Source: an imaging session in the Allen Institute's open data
# A few degrees of gaze change which cells answer a picture in the visual cortex of a running mouse

One neuron in this recording seemed to learn a picture. For the first twenty minutes it barely responded to it. In the last twenty its average response was more than ten times larger. The mouse was seeing these pictures for only the second session, so plasticity was the obvious explanation. But the mouse's eye had shifted by about three degrees. Whenever the eye returned to its old position, the response all but vanished again.

Many of its neighbours were also sensitive to gaze. The summed picture response changed little in an hour while the cells supplying it changed, and the eye explains part of that turnover. The same patch held cells that answer the disappearance of a picture, cells that grow stronger with repetition, and one cell that was most active when there was nothing to see.

## The circuit and the experiment

Excitatory neurons in layer 2/3 of primary visual cortex combine input from layer 4 and the thalamus with local excitation, inhibition and feedback, and send the result to higher visual areas. Each is driven from a small region of the retina, its receptive field. Fixing a mouse's head does not fix its eyes, so the same picture on the screen need not be the same picture in that field.

The Allen Institute imaged 76 of these neurons, 175 µm deep, in a 131-day-old female mouse. The cells carried the calcium indicator GCaMP6f and were sampled 31 times a second. The mouse had been trained to lick for water when a flashed picture changed. On this day the spout was withdrawn, and the eight pictures came from a set she had met in just one earlier session.

For an hour a picture appeared for 250 ms, followed by 500 ms of grey. It repeated about a dozen times before another replaced it. There were 358 such changes, and 199 scheduled flashes were omitted. Five minutes of grey screen came before and after, and ten showings of a 30-second film ended the session.

Although nothing could be earned, the mouse ran for 94% of the hour, at an average of 38 cm/s, and covered 1.7 km over the session. Nearly everything below therefore describes the cortex of a running animal. Response sizes are percentage increases in fluorescence after removal of stray screen light and the glow from surrounding tissue. Eye angles are approximate, because they rest on an assumed camera scale.

## About two cells signal each flash

Of the 76 cells, 44 responded reliably to at least one picture. Of these, 21 answered only one picture and 14 answered two. Altogether there were 86 effective pairings of a cell with a picture, which I call responses below.

Single flashes recruited far fewer cells. On average two produced a clear calcium transient, meaning a rise of five times the noise. The median responsive cell did so on only 12% of the flashes of its best picture. Across all cells the median rate was 0.7 transients a minute, and the eight busiest cells supplied half of the total. The typical transient was a 29% rise, and the largest exceeded 400%. Small events, including many single spikes, will have been missed.

The population nevertheless identified the picture on 86% of held-out flashes, where chance is 12.5%. Some quiet cells may have been waiting for other input: nine of the 21 cells that reliably answered a moment in the film had no reliable picture response, though running also varied with the film. Sparse but informative coding is well established in this cortex (Yoshida and Ohki, 2020, Nature Communications). It probably arises because strong inhibition lets a cell fire only when the scene closely matches its inputs.

## Small eye movements can switch responses on and off

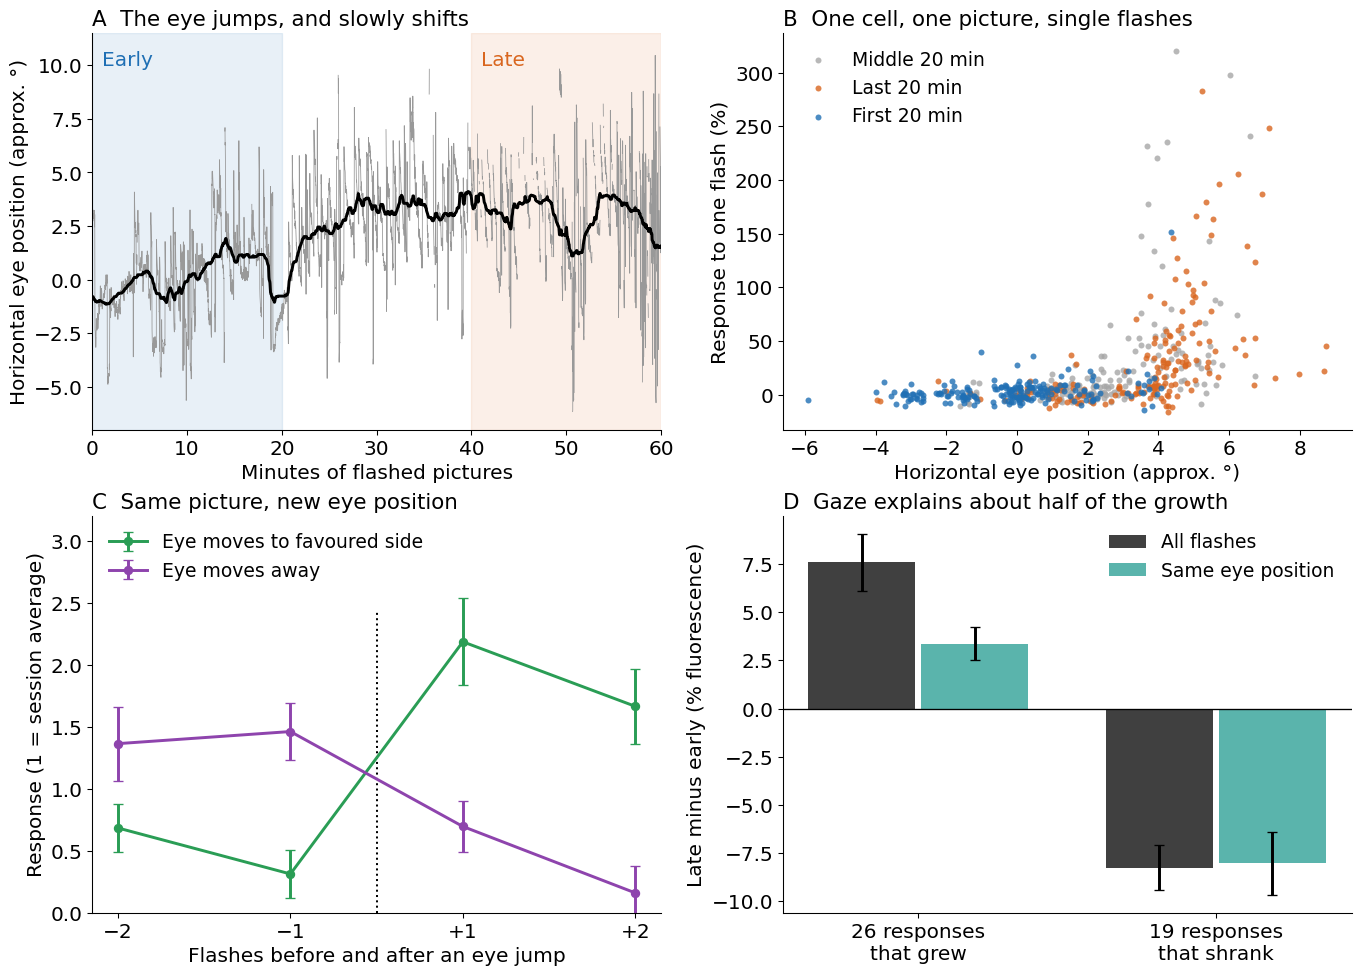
The eye made horizontal jumps of several degrees, on top of a slow shift (panel A); smaller vertical movements largely went with them. Within five-minute stretches, which leave little room for slow change, 46 of the 86 responses, in 34 cells, depended on horizontal eye position. When the eye record was slid out of register with the neural record, at most one did. Running speed mattered for about a fifth of the responses, and pupil size and sideways movement of the brain for few or none. Allowing for those three factors did not weaken the effect of gaze.

The cell described at the start was the most striking case (panel B). With the eye on one side of a zone about two degrees wide, its picture evoked a rise above 20% on 4% of flashes. With the eye on the other side, it did so on 80%. Within the last twenty minutes alone the figures were 4% and 87%, so elapsed time cannot explain the difference.

Eye jumps provided a natural experiment. On 61 occasions the eye moved, typically by five degrees, between two flashes of the same picture. Each gaze-sensitive response had a favoured side, known from other parts of the session. After a jump toward that side, responses averaged over two flashes rose from 0.5 to 1.9 times their session average. After a jump away they fell from 1.4 to 0.4 (panel C; error bars are standard errors). The cells changed in the predicted direction after 52 of the 61 jumps. A general burst of arousal with each eye movement would not give opposite effects in this way.

The likely mechanism is retinal. A small shift carries an edge into or out of the effective part of a receptive field, and the spike threshold turns a modest change of input into a large change of output. At least two cells favoured opposite eye positions for different pictures, which fits this account better than a signal about eye position itself. Receptive fields were not mapped, so it remains an inference. Gaze also left most flash-to-flash variation unexplained. It predicted 5% of the variance for the average response, measurement noise included, and about a third at best.

## The active cells change within the hour, and gaze explains only part of it

Between the first and last twenty minutes, 45 of the 86 responses changed reliably, 39 of them more than twofold. Twenty-six grew and 19 shrank, while the sum of all responses rose by just 9%. Total activity was less steady: clear transients became about 15% more frequent, and spiking inferred from the calcium signals rose by 45%. The turnover could matter to a downstream circuit. A fixed readout fitted to the early activity identified 92% of held-out early flashes but only 69% of late ones. A readout fitted to the late activity reached 84%.

Over the same period the average eye position moved by about three degrees. At matched eye positions, 56% of the growth disappeared (95% interval 24 to 77%; panel D above). The cells' sensitivity to quick changes of gaze gave a similar answer, predicting 53% of the slow growth.

The shrinking responses were more mixed. About eight favoured the old eye position and owed some 40% of their loss to the shift, while in a few others the shift masked a steeper fall. On balance, gaze accounted for only 3% of the decline (interval −26 to 31%). Running slowed from 48 to 30 cm/s and the pupil widened by 7%, yet the cells' short-term sensitivity to these explained little of the turnover. A drifting focal plane is an unlikely general cause. Changes in a cell's resting brightness were unrelated to changes in its responses, and four cells gained for one picture while losing for another. The opening cell was one of them, and its response to a second picture fell from 12% to 3%.

Changes in behaviour are known to pass for drift in the cortical code (Sadeh and Clopath, 2022, eLife). Here the moving eye accounts for about half of the growth, leaving the rest and most of the decline unexplained. My guess for the decline is slow habituation over the nearly 600 flashes of each picture. In keeping with this, the flash response of the surrounding mesh of axons and dendrites fell by a third. An unmeasured change in state or in the eye's optics could also contribute.

## Responses are spread through the flash and the gap

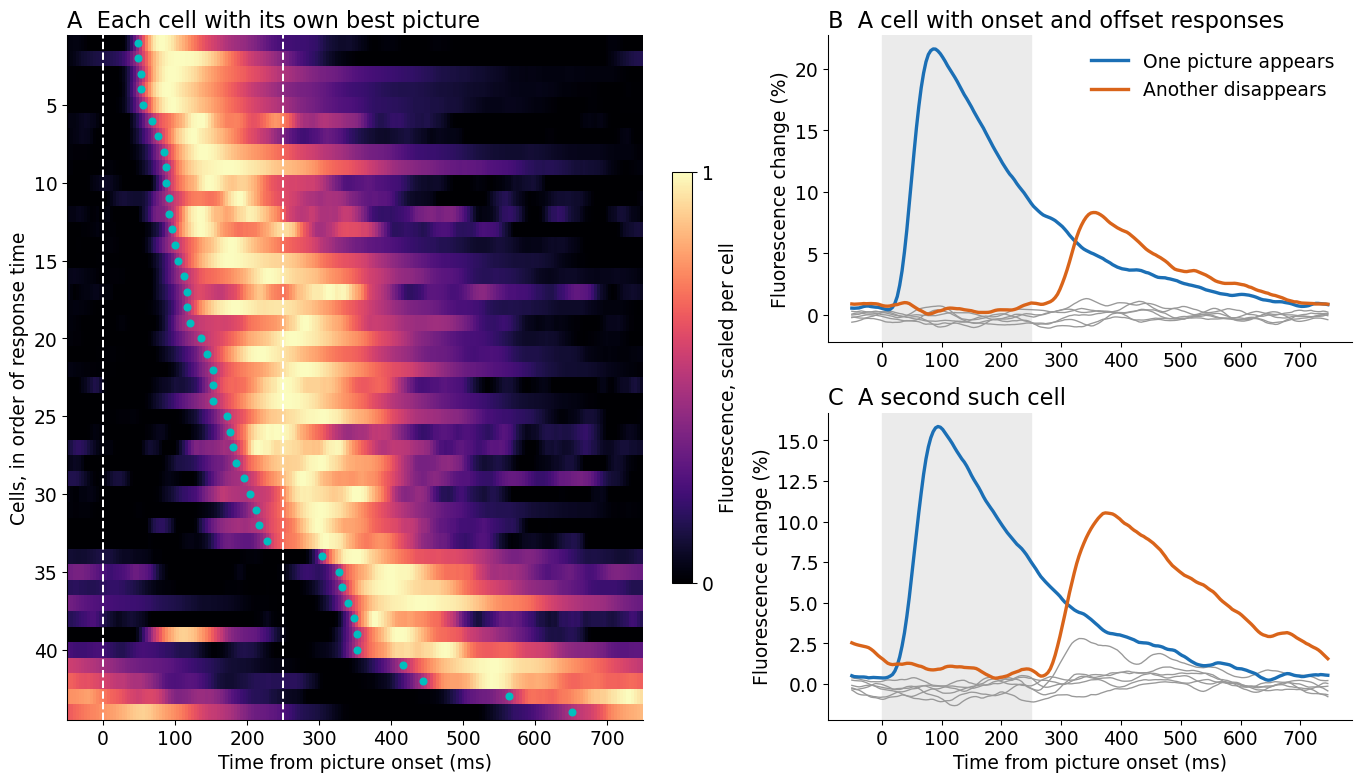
Each cell answered its own best picture at a characteristic moment (panel A; dashed lines bound the picture, and dots mark when the response reached half its height). For 33 cells the strongest response arrived while the picture was on, between 47 and 230 ms after onset, with a median of 116 ms. Seven cells responded best 54 to 103 ms after the picture vanished. Four came later still, about 415 to 650 ms after onset, the last being the grey-screen cell described below. The order was reproducible: a cell's timing typically differed by 9 ms between independent halves of the trials.

A quarter of the responsive cells thus did their main work on a grey screen. The group just after the flash looks like a true response to disappearance. No response reached half height between about 240 and 300 ms, and then 19 did so within the next 55 ms. One cell answered the end of five different pictures, with times that all lay within 25 ms of each other. Flash duration never varied, however, so a long fixed delay from onset cannot be strictly excluded.

Two cells showed a revealing symmetry (panels B and C; shading marks the picture, and thin lines are the other six pictures). Each responded 50 to 54 ms after one picture appeared, and 63 to 64 ms after a different picture disappeared. This is expected of a classical simple cell, whose receptive field has separate regions for brightening and darkening. Removing a pattern of the wrong polarity changes the light in the same direction as presenting the right one. For such cells the return to grey is a second stimulus, roughly the negative of the first.

## One cell is most active when the screen is blank

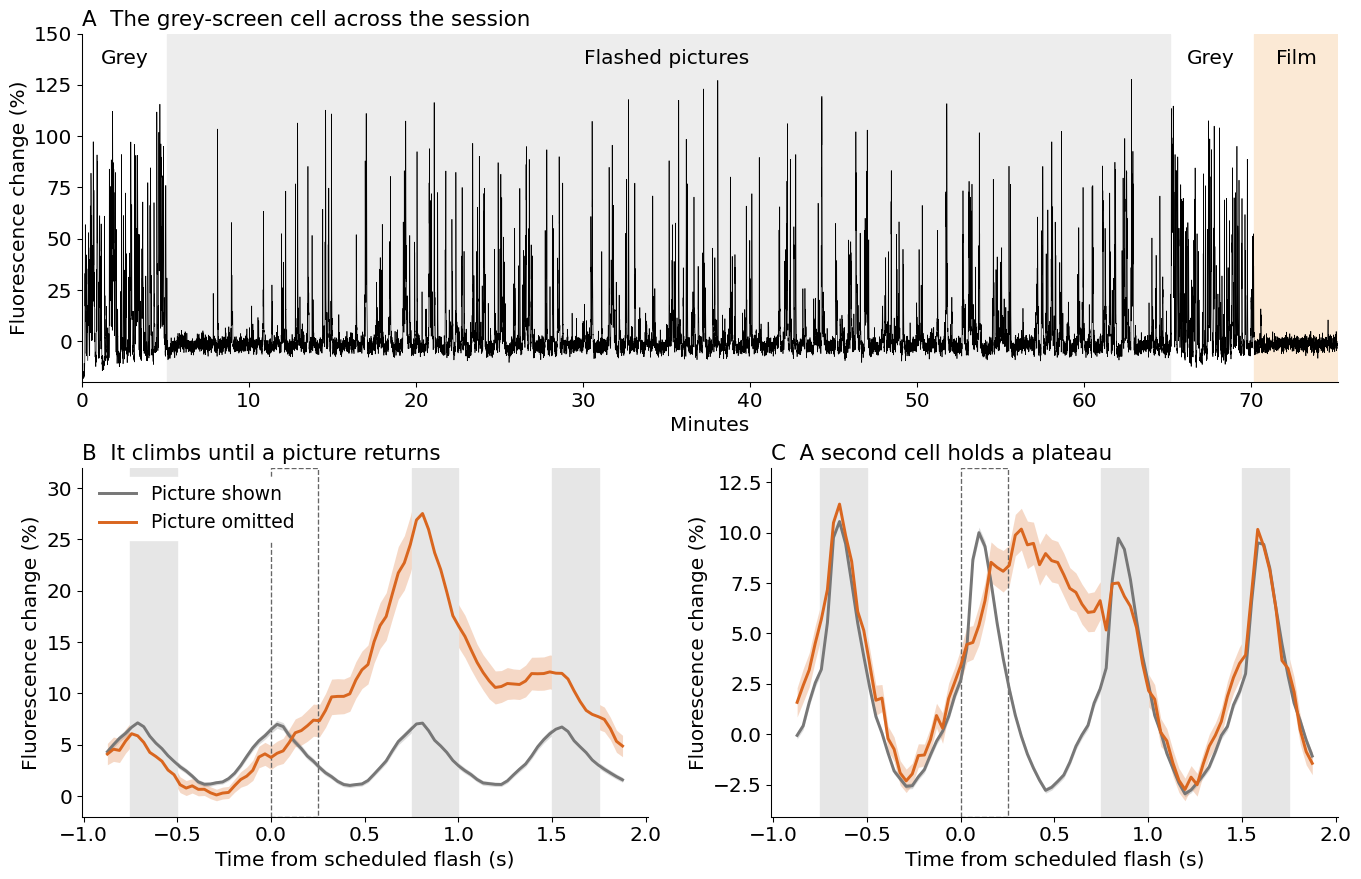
During the opening grey screen most cells were silent, even though the mouse ran at 49 cm/s. Fifty-nine of the 76 produced no clear transient in five minutes, against about 35 in the closing grey period, when she ran less. In the opening period a single cell supplied two-thirds of all inferred spiking.

That cell was active, meaning more than 20% above baseline, for 36% of the first grey period and 30% of the second. The figure fell to 9% during the flashes and to 0.2% during the film (panel A). When the flashes began, it stopped for 166 seconds.

Later it began to escape in the gaps between pictures, and its escape depended on what it had just seen. After three of the pictures it was active at the end of only about 1% of gaps. After the other five it was active in 10 to 28%. With the three most permissive pictures, escapes rose from about 7% of gaps after the first two flashes to 23% from the ninth flash on, as if the suppression were tiring.

An omitted flash lengthens the gap to 1.25 seconds. The cell then kept climbing until the next picture cut it off (panel B), and it was active at the end of 30% of these long gaps, against 11% of ordinary ones. A second cell also rose during every kind of gap on average, gave a brief response to most pictures and then dropped sharply. During omissions it held a plateau (panel C). Only these two cells showed a substantial rise during omissions.

Such activity could be read as a signal that a prediction has failed. Release from suppression explains it more simply. Both cells began rising before the flash was due, and the first was busy on a grey screen before any rhythm existed. It also stayed quiet through 41 of the 44 omissions that followed two of its three most suppressive pictures, although those omissions were just as surprising. After the remaining one it escaped in 7 of 21, so that suppression may wear off sooner. Its activity was unrelated to how much the mouse slowed.

Electrical recordings in this task likewise show visual cortical firing that ramps straight through omissions (Nitzan and Buzsáki, 2025, Science Advances). In imaging studies, ramping between familiar pictures and suppression by contrast are typical of VIP inhibitory interneurons and rare in excitatory cells (Garrett et al., 2020, eLife; Millman et al., 2020, eLife). These two cells carried an excitatory genetic label, though their identity was not otherwise confirmed. I suspect the first receives steady excitation that visually driven inhibition holds in check. The second was no busier on steady grey than during the flashes, and may instead rebound after each picture.

## Repetition weakens some cells and strengthens others

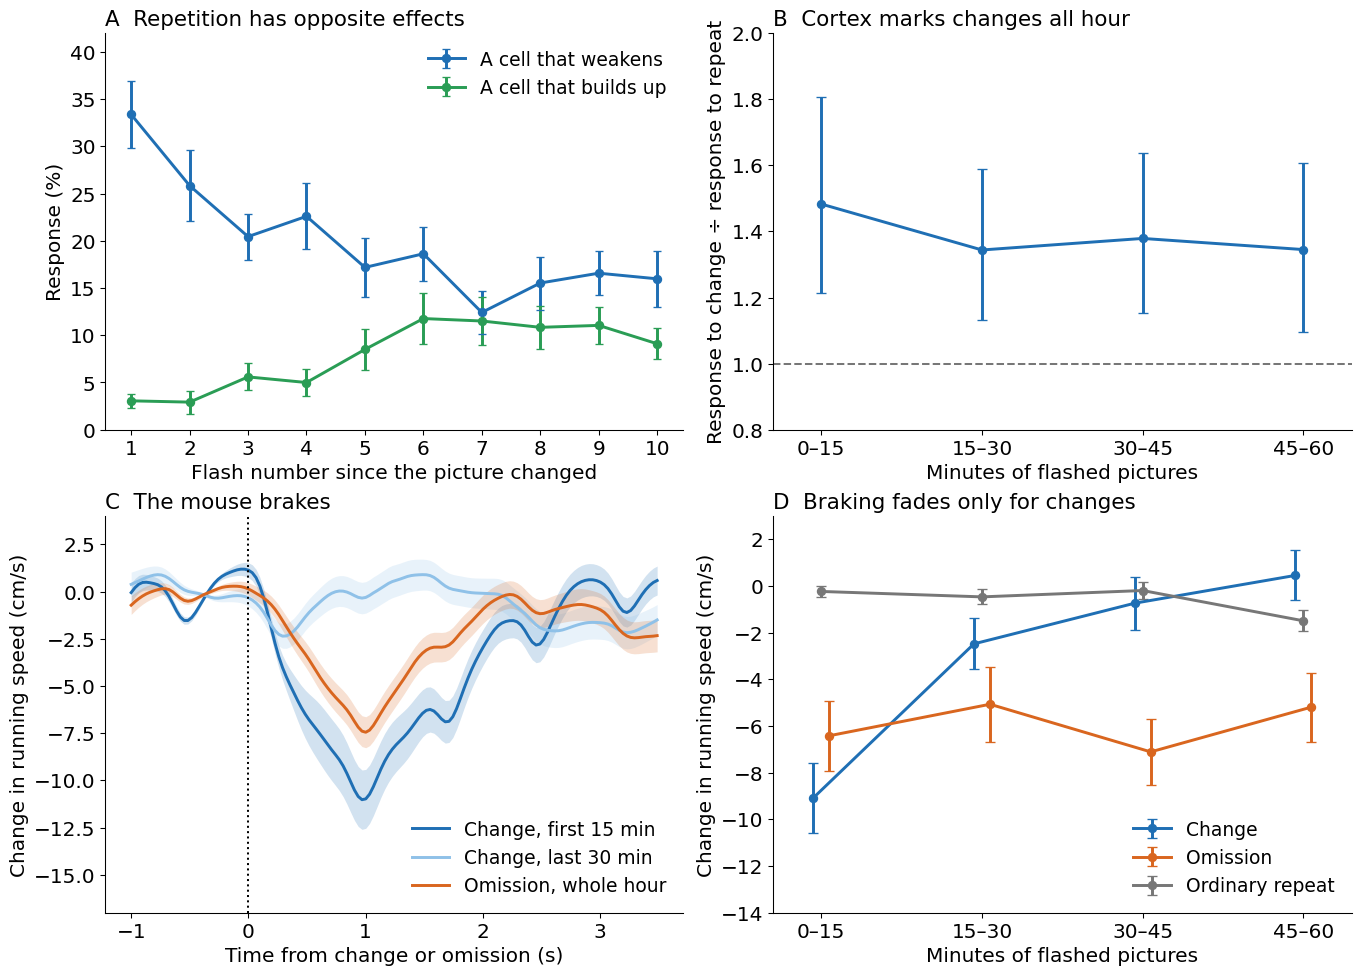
Leaving those two cells aside, the summed response to a newly changed picture was 1.38 times the response to its fifth and later flashes (95% interval 1.14 to 1.67). Most of the excess was gone by the second flash. Responses to a picture's disappearance showed the effect too, with a ratio of 1.67.

The average concealed opposite behaviours (panel A). Nine cells reliably weakened with repetition, and four reliably strengthened. In those four the first flash evoked only 29 to 47% of the later response, and one needed about six flashes, nearly four seconds, to reach full size.

A pause partly reset these effects. The more a cell favoured a changed picture, the more it tended to favour the flash after an omission, although that picture was unchanged (rank correlation 0.44 across 42 cells). Part of the response to change may therefore reflect rested inputs, with no need for a comparison against a remembered picture.

Depression of excitatory synapses could produce the weakening, and fading inhibition could produce the strengthening. Both directions of adaptation are known in mouse visual cortex, where they reflect the balance of input from parvalbumin and somatostatin interneurons (Heintz et al., 2022, Nature Communications). Those interneurons were not recorded here.

## The cortex keeps marking changes as the mouse's braking fades

In the first 100 seconds, ten successive picture changes each cut the mouse's speed by 13 to 55 cm/s, as if she were stopping to drink. The reaction then faded. About a second after changes that found her running, she had slowed by 9.1 cm/s in the first quarter of the hour, 2.5 in the second, 0.7 in the third and not at all in the last (panels C and D). In the last half hour only a brief, earlier dip of about 2 cm/s remained.

Omissions slowed her by 5 to 7 cm/s in every quarter, against 0.6 cm/s for ordinary repeats. Slowing after omissions has been reported before (Nitzan and Buzsáki, 2025), and its persistence here shows that she still registered the flashes. Her speed even followed the closing film, swinging on average between 6 and 60 cm/s at repeatable moments.

The responsive cells kept their preference for changes throughout. With the eight pictures weighted equally, the ratio of change to repeat responses was 1.48, 1.34, 1.38 and 1.35 in the four quarters (panel B, with 95% intervals), and in the surrounding tissue it stayed near 1.6. Some measures did decline, mainly because activity on repeats grew. For inferred spiking across the population the ratio fell from 2.9 to 1.8, and a noisy average of fluorescence that included the unresponsive cells showed no preference in the last quarter. But the size of the cortical response did not predict braking on single changes (correlation −0.01), and the preference remained on changes at which she did not slow.

A plausible reading is that braking for changes was a trained habit that died away without water, while braking for omissions never depended on reward. She may also simply have grown used to the pictures. Either way, the cause probably lay mainly outside these cells.

## How far this reaches

These results come from one plane in one mouse on one day, and the rarer behaviours rest on one to four cells each. Constant running left little range over which to test arousal. Eye tracking was lost for 15% of the last twenty minutes, and errors in tracking would make gaze seem less important than it was. The best-supported lesson is that layer 2/3 cells can be selective enough for a few degrees of gaze to change which of them fire. A cell that appears to acquire a picture during an experiment may have been given a different view of it.

